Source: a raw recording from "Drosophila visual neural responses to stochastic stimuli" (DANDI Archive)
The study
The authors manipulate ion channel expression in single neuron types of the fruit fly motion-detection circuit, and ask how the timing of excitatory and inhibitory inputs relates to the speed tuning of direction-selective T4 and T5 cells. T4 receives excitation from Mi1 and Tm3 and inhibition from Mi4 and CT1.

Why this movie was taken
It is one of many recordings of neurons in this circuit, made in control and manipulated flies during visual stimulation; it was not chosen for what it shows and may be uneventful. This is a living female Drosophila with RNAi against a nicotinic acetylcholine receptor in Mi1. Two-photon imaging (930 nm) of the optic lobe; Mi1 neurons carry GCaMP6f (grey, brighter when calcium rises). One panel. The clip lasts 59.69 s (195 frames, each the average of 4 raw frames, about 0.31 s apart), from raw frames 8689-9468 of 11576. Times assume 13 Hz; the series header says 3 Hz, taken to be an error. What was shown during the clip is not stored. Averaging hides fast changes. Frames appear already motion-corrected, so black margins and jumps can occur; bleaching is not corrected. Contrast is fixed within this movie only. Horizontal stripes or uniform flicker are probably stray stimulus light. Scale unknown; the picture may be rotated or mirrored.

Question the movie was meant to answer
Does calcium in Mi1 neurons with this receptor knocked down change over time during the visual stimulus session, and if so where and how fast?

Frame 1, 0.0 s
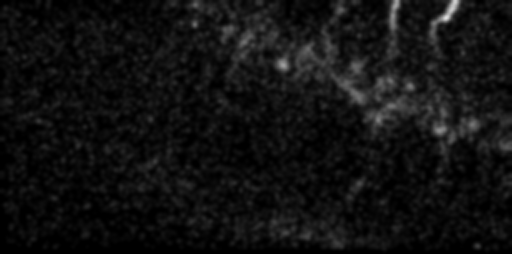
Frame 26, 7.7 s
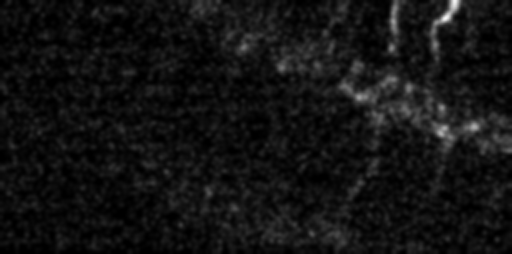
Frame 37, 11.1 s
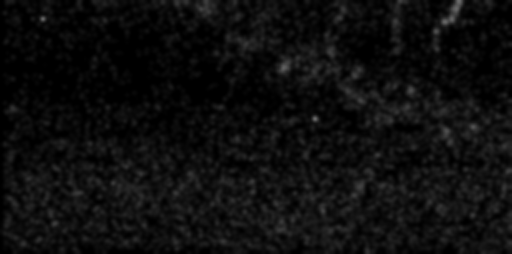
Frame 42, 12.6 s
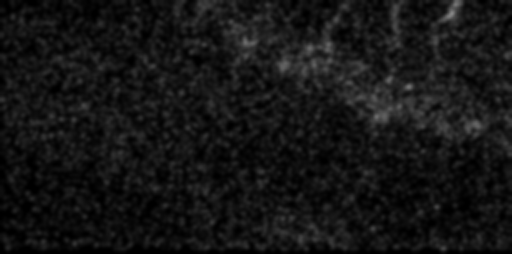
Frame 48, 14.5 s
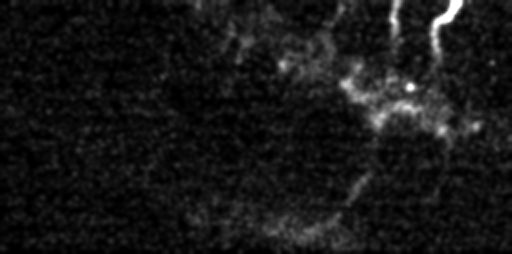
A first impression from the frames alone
Mi1 signal in a few neighbouring columns rises in six spells about ten seconds apart, at nearly equal mean stray light. Seen: six bright spells (about 3.7-7.7, 13-18.5, 25.2-27.4, 34.2-36.6, 43.7-48.6 and 53.5-58.5 s) fall in stretches of steady stray light, with low signal between. The notes measured roughly 1.7 to 1.9 times more signal at nearly equal mean stray light. Known: Mi1 is an ON cell released from L1 glutamatergic inhibition when local light rises. Inference: Mi1 may follow the temporal structure of the stimulus rather than mean light, even with a nicotinic receptor reduced. The fly or brain may instead move in step with the stimulus.

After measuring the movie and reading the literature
Some fly visual neurons brighten between flicker periods
In one fly, two neighbouring columns of the light-detecting neuron Mi1 were brighter in almost all of six spells of steady stray light than during flicker, but a second fly of the same genotype did the opposite and two other flies barely changed, so this is not a general rule for Mi1.

Two decisive tests cannot be run: a calcium-insensitive reference for axial motion, and alignment to the stimulus file. A same-genotype fly comes out against any general claim.

Mi1 is a columnar ON neuron feeding the motion detector T4. The reader saw six bright spells and proposed that Mi1 follows the temporal structure of the stimulus. The spells are real. A clock built only from dim background shows stray light alternating every 5 s between regular fine stripes and irregular bars; a steady screen alternating with flicker is the likely, inferred reading. Mean light is equal (11.88 v 11.56) but frame-to-frame SD is 1.04 v 2.44.

Bright structures are 1.51 times brighter in steady epochs. The middle stalk rises in 6 of 6 cycles and the right stalk in 5 of 6; the left stalk does so in 2 and a left bouton in 1, and more distant left sites lie between. The change runs through axons and the opposite arbor (map). Against it, a random-phase surrogate gives p=0.065, and the cycle at 43-48 s is weak.

Could processing make this? Averaging four frames hides fast responses but keeps the mean; the excerpt limits us to six cycles. The clip at zero affects 2.4% of background pixels in steady and 4.6% in flicker epochs. With gamma undone the ratio is 1.57, without background subtraction 1.42, and in matched-light, nearly unshifted frames 1.46. Single-plane imaging could still turn axial movement into brightness. The left stalk's stability (1.05, against 1.83 beside it) argues against uniform defocus, not against local deformation.

These columns also follow flicker: signal one frame (0.31 s) after the light correlates at 0.37-0.57 in five sites, against -0.01 to 0.14 in three blank patches. So, in this fly, sites with and without the slow lift share a fast luminance response.

The pattern fails to repeat in 3 of 3 judgeable movies. Fly 289, same genotype, has the reverse sign (0 of 10 epochs positive; 0.74 in matched frames), and no delayed flicker following (0.02). The potassium-channel fly and the moving control are nearly flat (0.99, 0.94). Two more movies could not be judged. Thus neither a general Mi1 preference nor an effect of knockdown is shown.

Commitment: stimulus-locked slow calcium in this fly, about 60%. L1 disinhibition is possible but untested. Sustained Mi1 responses to light are published (PMC13211874); what is left as new is uneven slow lift between neighbouring columns in one fly. The source paper could not be opened.

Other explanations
1. Axial movement or local tissue deformation in step with the stimulus: about 20%. For: no red channel; not excluded. Against: the ratio is 1.55 in frames shifted <=1 px, and the left stalk beside the middle one stays at 1.05 while the middle reaches 1.83. 
2. Slow fluctuation that lines up with the clock by chance: about 15%. For: surrogate p=0.065, six cycles, weak cycle 5, opposite sign in 289. Against: 10 of 10 epochs (shared neighbours); 0.1 Hz is the top frequency in 593, 289 and weakly 170. 
3. Stray-light leak or display processing: about 3%. Matched-light ratio 1.47, no-subtraction ratio 1.42. 
4. Stimulus-locked behaviour or arousal: about 15%, a subtype of stimulus locking; no behaviour stored, not testable. 
5. Effect of the nAChR knockdown: unsupported; the same genotype gives the opposite sign and the one judgeable control moves (signal-dx r -0.73). 
Percentages are rough judgements and overlap.

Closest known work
Nearest: PMC13211874 (opened, passages). Mi1 GCaMP6f responds to full-field light with a transient followed by a sustained plateau. Same: cell type, indicator, sustained component. Differs: flashes; no steady-versus-flicker alternation or column differences in the passages read. Left as new: a slow level tied to the epoch, unequal between columns, in one fly. 
PMC6079023 (opened, passages): activating L1 lowers Mi1 calcium; supports a possible mechanism, no flicker test in the passages read. 
PMC11450186 (opened, passages): intermediate-brightness interval before white noise to capture baseline; no matching Mi1 result in the passages read. 
PMC8371135 (opened, passages): grey then ternary noise; not Mi1 data in the passages read. 
PMC8967382 (not opened; seen): contrast and luminance channels to ON and OFF pathways; related in topic only.

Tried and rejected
A first motion script failed and was replaced. Movie 476: ratio 0.613 disregarded, as jumps blank much of its first half and background differs (0.80). Movie 391: clock correlation only 0.13. Decoupling of columns in steady epochs: pair correlation 0.61 v 0.63, no difference. Delayed flicker following as a general Mi1 result: rejected, absent in 289 at lag 1 (0.02) and in 170; in 495 it is 0.34 but movement is strong. 'Left column does not change at all' was narrowed to 1-2 of 6 cycles. Searches on contrast adaptation and nAChR knockdown were refused at the limit, so the literature check is incomplete there.

